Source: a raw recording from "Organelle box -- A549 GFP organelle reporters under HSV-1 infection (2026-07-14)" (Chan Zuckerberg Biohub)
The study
Live A549 human lung adenocarcinoma cells, each well carrying one GFP-tagged organelle marker, are filmed uninfected or infected with mCherry-tagged herpes simplex virus 1 at MOI 3. For this marker there are 18 uninfected fields (wells A2, B2) and 32 infected fields (wells C2, D2).

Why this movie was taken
It is one control field of a collection comparing organelles with and without infection; nobody chose it for what it shows. Four panels of one field: top left, GFP labelled EDC4 (P-bodies), but the name is doubtful, as the pattern matches ATG101 (autophagosome formation sites) on other plates and lines may have been swapped; top right, label-free phase, one plane; bottom left, virus mCherry, one plane (no virus was added here); bottom right, Hoechst (DNA), one plane. GFP is a maximum projection that may not span the whole cell depth. Spinning-disk confocal, 0.351 µm per pixel. Seven frames, 3 h apart, 0 to 18 h after virus was added to the infected wells; cells can move, divide or detach unseen between frames. Gamma 0.7, fixed contrast, bright parts may saturate; no bleaching, drift or focus correction.

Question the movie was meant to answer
Without virus, how do the GFP pattern, the cells and their nuclei look over 18 h, and does anything change?

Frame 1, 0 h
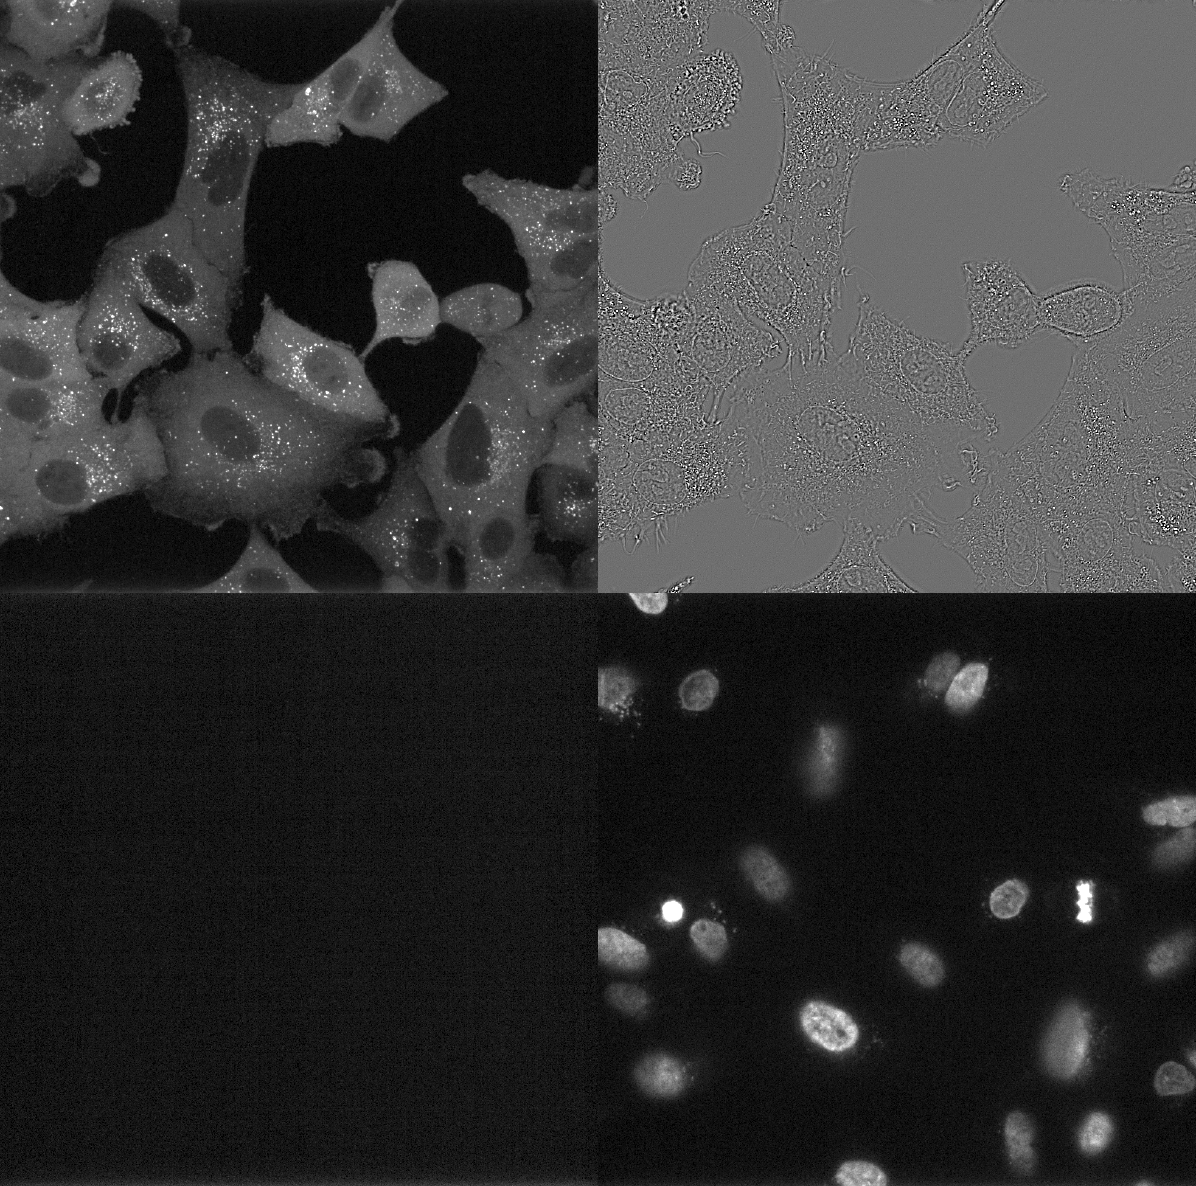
These A549 lung carcinoma cells are growing as a healthy, subconfluent epithelial culture: flat, spread cells touch in loose groups, extend ruffled or spiky edges into open space, and keep smooth oval interphase nuclei. The tagged protein divides between a diffuse cytoplasmic pool, largely excluded from nuclei, and many small puncta, often crowded to one side of the nucleus. If it is EDC4, the puncta are P-bodies, condensates of mRNA-decapping factors and repressed mRNA; if it is ATG101, they are sites where the ULK1 complex starts autophagosomes. Their number and perinuclear crowding perhaps favour ATG101, but one frame cannot settle it. Either structure could respond to HSV-1, which reshapes host mRNA turnover and autophagy, so this field sets the baseline for drift without virus; the mCherry channel is accordingly blank.

The population is cycling. One rounded cell is in metaphase, its chromosomes aligned in a dense plate seen edge-on, and it holds few bright puncta, although its immediate interphase neighbour also has few. A compact, intensely Hoechst-stained sphere is probably a pyknotic nucleus from a dying cell, so some death occurs without infection. Faint extranuclear Hoechst specks beside several nuclei may be dye in lysosomes or cytoplasmic DNA.

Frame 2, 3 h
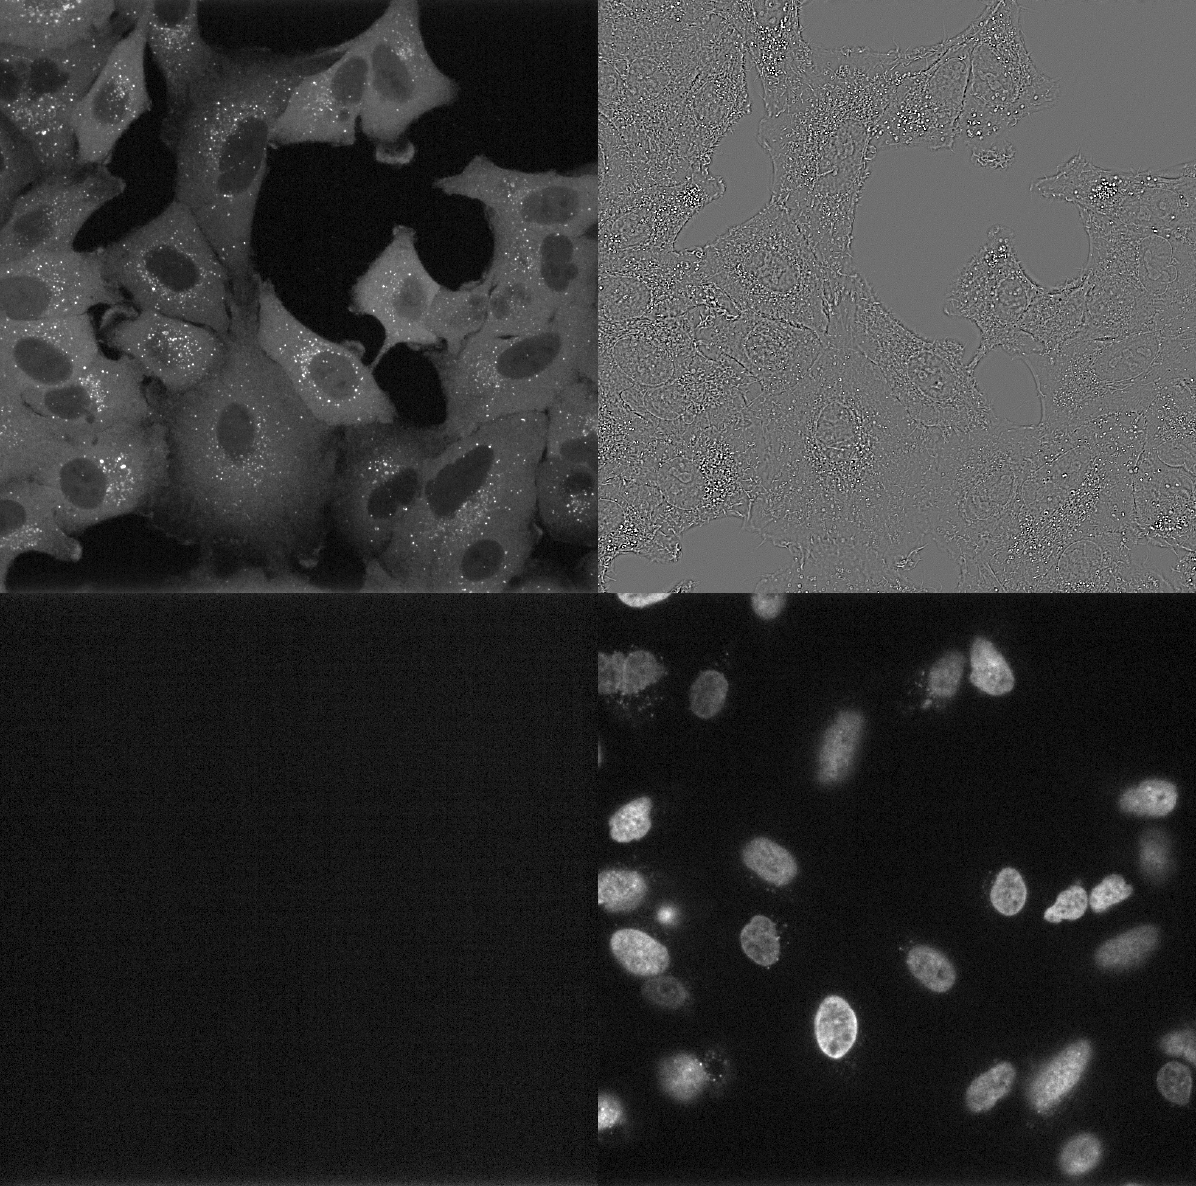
The metaphase cell has divided its chromosomes between two small, lobed nuclei, separated along the expected spindle axis, with decondensed chromatin typical of early G1. The daughters have flattened against their neighbours and hold almost no bright puncta, so assembly has not yet recovered there, though the mother's similarly sparse neighbour argues against a purely mitotic effect.

The interphase population has also changed: puncta per cell area fall by about 30%, and the total falls although cells have entered the field. Individual flat cells that stay in view lose puncta too, while the diffuse pool drops only about 6%, so bleaching or simple dilution by spreading explains it poorly. Settling after plating or handling is a guess. Uninfected cells therefore already lower their puncta in the first 3 h.

Elsewhere cells migrate and spread: a compact, spiky cell has elongated, neighbours have extended lamellae, and entry at the left edge narrows several gaps. The pyknotic body persists but is dimmer and blurred, through DNA breakdown or a shift in focus.

In one cell, enlarged puncta share a granule-rich perinuclear zone with Hoechst specks, but specks and puncta do not clearly coincide, so this does not identify the marker. The mCherry channel remains blank.

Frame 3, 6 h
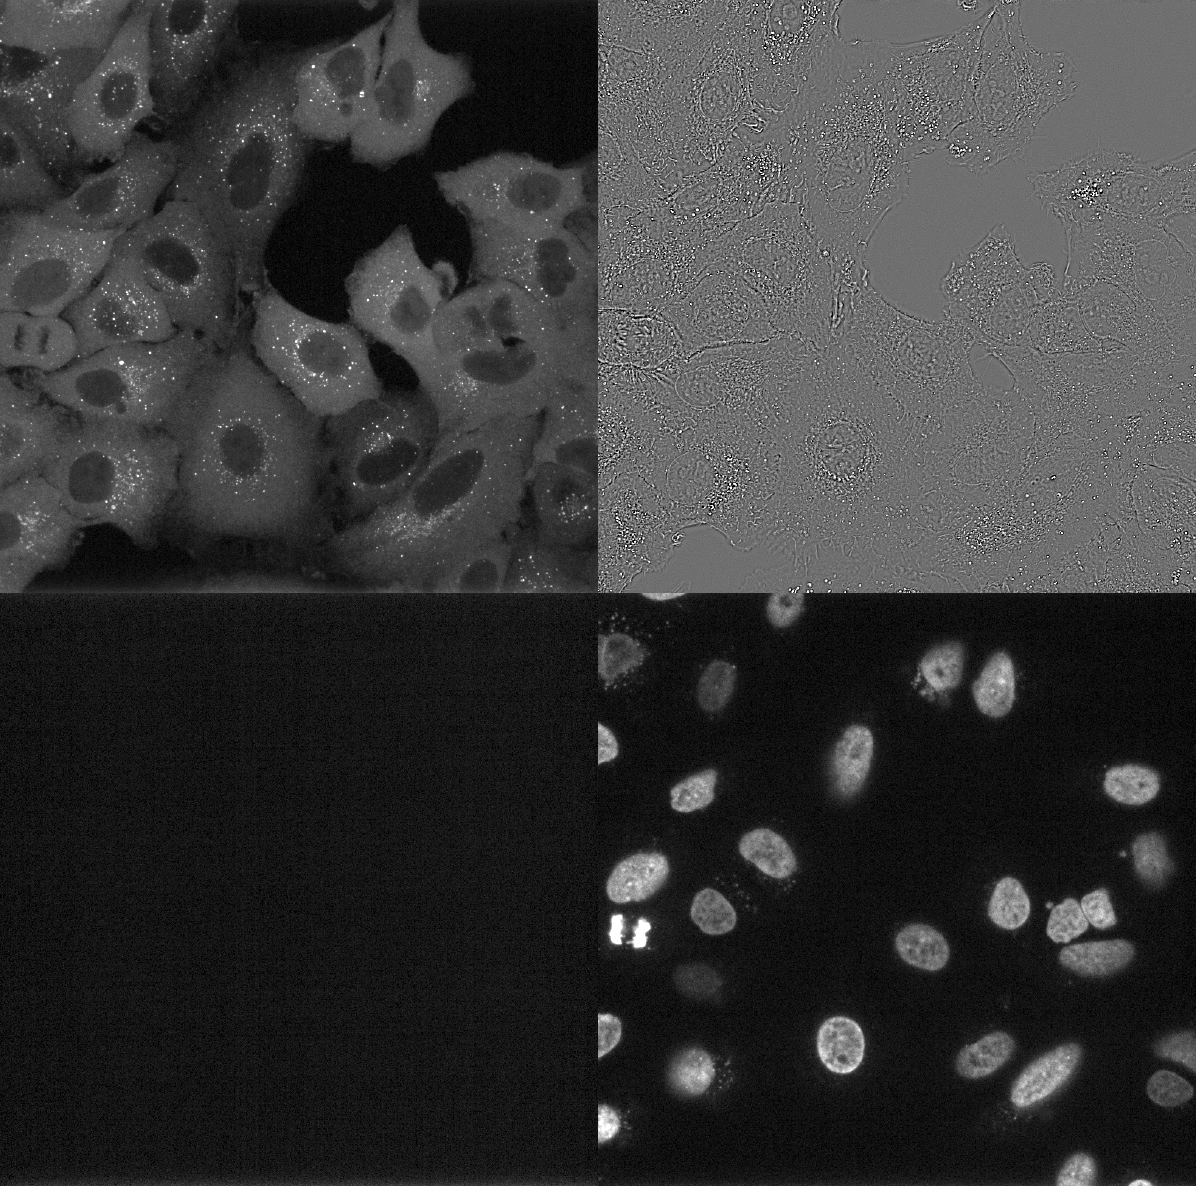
Another cell is dividing, so the uninfected population is still cycling: at the left edge a rounded cell is in anaphase, with two dense, parallel sets of chromosomes that exclude the diffuse GFP. It probably arose from the oval interphase nucleus seen there at 3 h. It has almost no puncta, far below the field's average density, which strengthens a mitotic effect without identifying the marker: in other work, P-bodies disassemble around mitotic entry (PMC3534667), and ATG13-marked autophagosome initiation is repressed in mitosis (PMC7138195), although autophagic activity there is debated (PMC7282624).

The earlier daughter nuclei have become fuller and now lie almost touching, with a small Hoechst body beside one, perhaps a micronucleus. Both appear under one rounded GFP outline, but a faint line in phase runs between them; overlapping daughters are therefore at least as likely as failed cytokinesis. Bright puncta remain sparse there.

Spreading cells narrow the central gap further. The pyknotic body is gone from view, through clearance, detachment or focus. Interphase cells keep perinuclear puncta at close to their 3 h density, so the early fall has largely levelled off. The mCherry channel stays blank.

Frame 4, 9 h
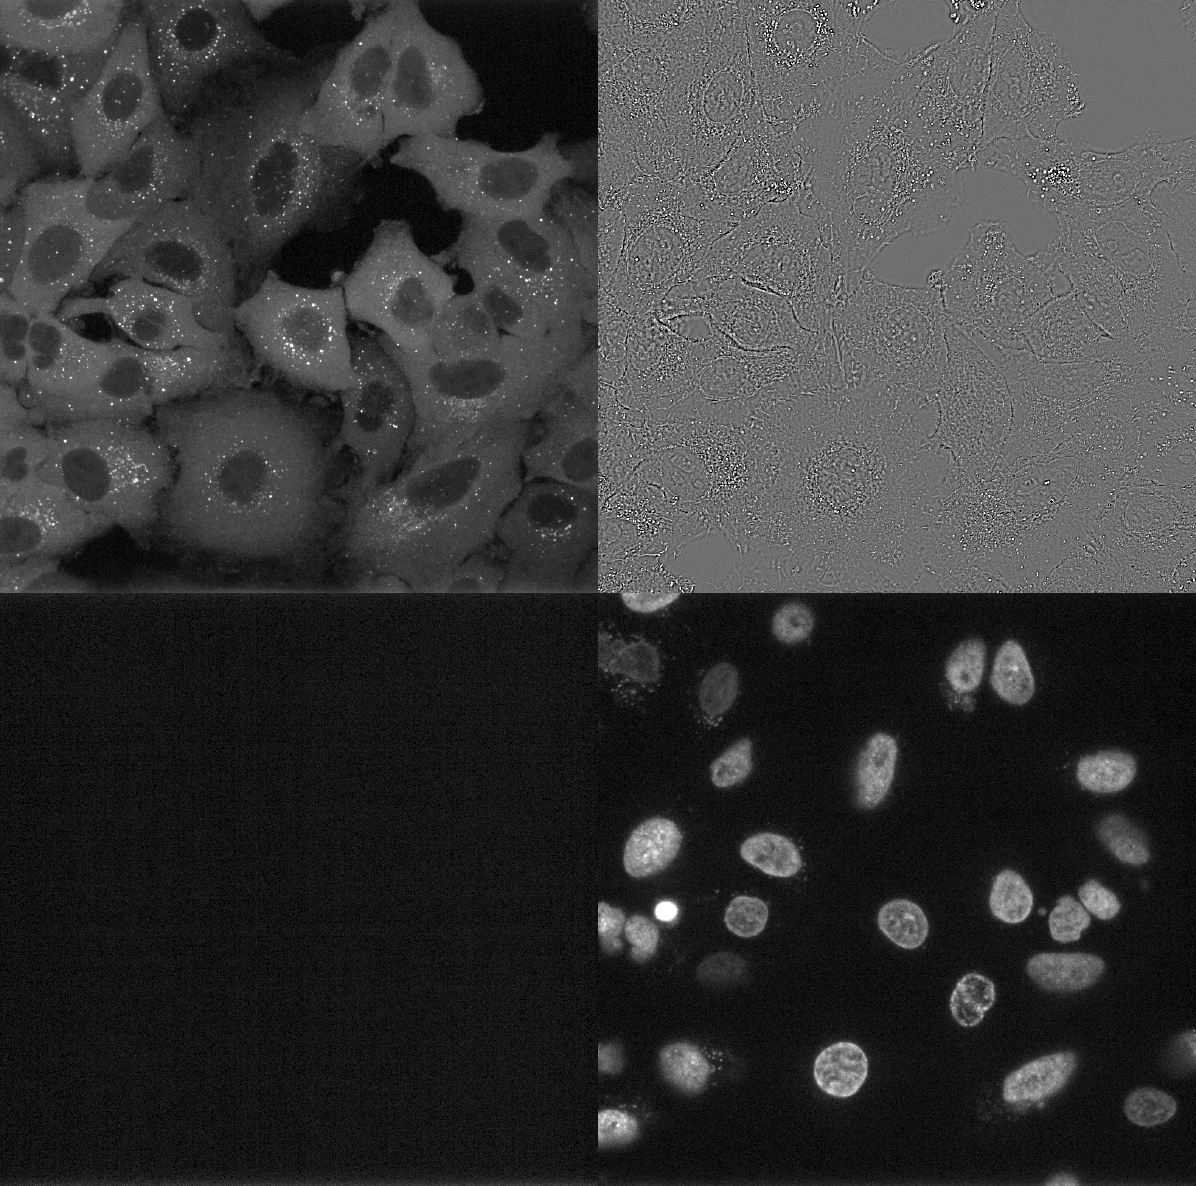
The second observed division has progressed from anaphase to early G1, and puncta have already returned. Where two chromosome sets stood at the left edge, two lobed, decondensed nuclei exclude the GFP again, with a phase edge between them that favours completed cytokinesis. Puncta crowd beside one nucleus, so recovery from an almost empty anaphase took less than 3 h. The older daughters are also easier to separate: a clear phase edge passes between their nuclei, favouring two overlapping cells over one binucleate cell. The presumed micronucleus persists beside one daughter, consistent with a chromosome segregation error, common in cancer lines.

A compact, saturated Hoechst sphere is again visible beside the left-edge daughters, next to a small gap between cells. It lies within about 2 µm of the pyknotic body of 0 and 3 h and matches the 0 h body in size, so it is probably the same dead-cell remnant back in the focal plane and no evidence of a second death. Below the central gap, one nucleus now has coarse, reticulated chromatin, perhaps early prophase or a stress response, in a still-flat cell that retains puncta.

Migrating cells extend across the gap and tighten contacts. Interphase puncta stay largely perinuclear, and mCherry remains blank.

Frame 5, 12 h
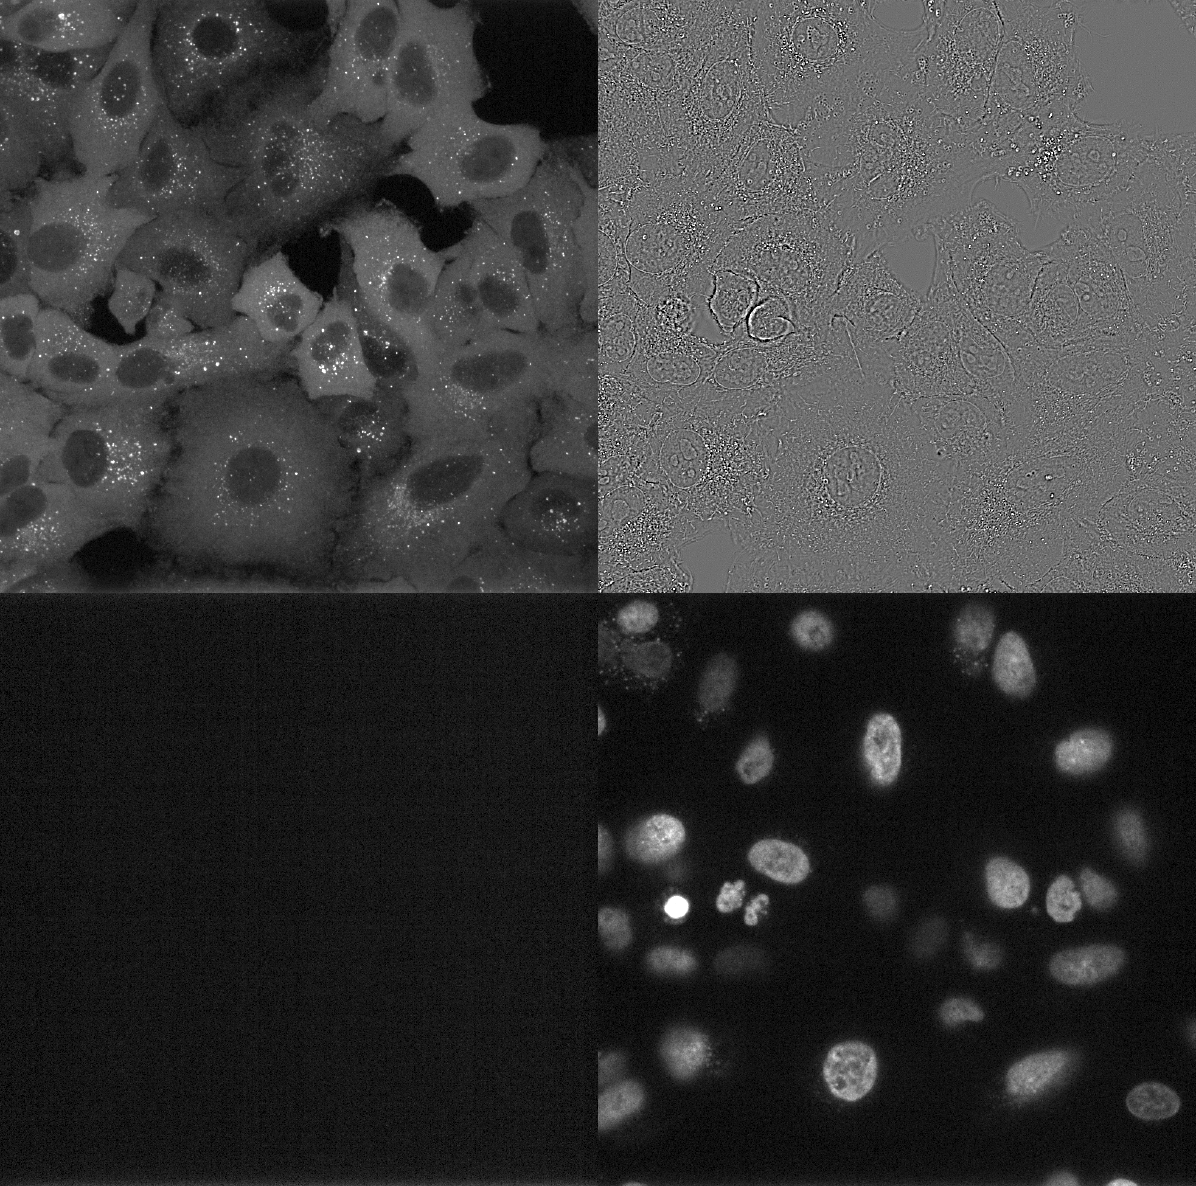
At least three cells divided within these 3 h, so proliferation continues without virus. The latest division is just finishing left of the central gap: where one oval nucleus sat at 9 h, two small, lobed, still-condensed chromosome masses lie in two rounded daughters with sharp phase edges, typical of late telophase. Together they hold about half their mother's puncta. The strongly GFP-expressing cell beside the gap has become two smaller, similarly bright cells, each with a dim, defocused nucleus. Below it, the coarsely reticulated nucleus has been replaced by two small, irregular ones, which favours prophase over stress for the 9 h appearance.

Both bright daughters already hold many clustered puncta, so any mitotic loss was quickly reversed there. The first daughters, sparse at 3 and 6 h, now carry puncta at or above the field's average density; their recovery was slower but not absent. This does not identify the marker.

The left-edge daughters have moved apart, confirming that they are separate cells. The pyknotic sphere persists with a round, granular body in phase, supporting a dead-cell remnant. The large flat cell's nucleus has begun to enlarge, by nearly a tenth in outline since 9 h, without rounding or chromatin condensation. mCherry stays blank.

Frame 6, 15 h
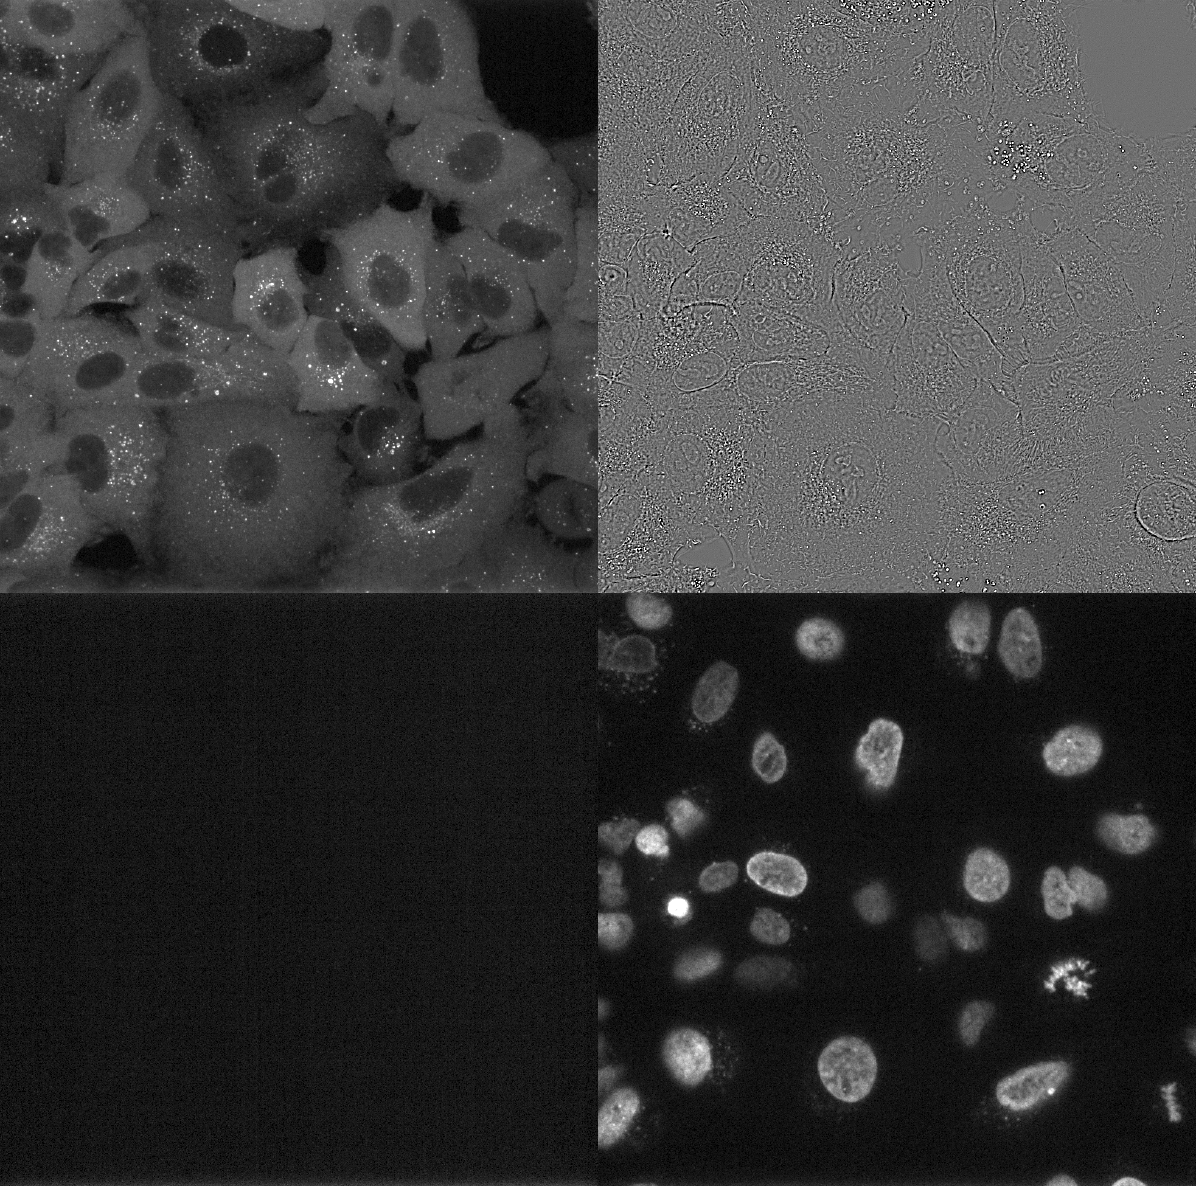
Two more cells have entered mitosis, and both had visible puncta at 12 h, giving the clearest before-and-after evidence so far that the puncta decline at division. Right of centre, a formerly oval nucleus is now an open arc of condensed chromosomes, typical of prometaphase. The nuclear GFP void has almost gone, as expected once the envelope breaks down, and detectable puncta fall from about 22 to 5 although the cell is still fairly flat. Near the lower right corner, a rounded cell holds an edge-on metaphase plate and has lost its bright cluster, though rounding could carry some puncta outside the projection. Both candidate markers allow this.

The telophase pair has spread, with smooth G1 nuclei and puncta again as dense as in their mother. Another left-side cell has probably divided, two smaller nuclei replacing one. The large flat cell's nucleus keeps enlarging, now about 410 µm² in outline, without division; its Hoechst signal does not rise with area, so growth or flattening is as plausible as extra DNA.

The first daughters' nuclei overlap in the image, but a sharp phase edge runs between them, so they belong to two cells and cytokinesis was completed. The central gap narrows, the pyknotic sphere persists, and mCherry stays blank.

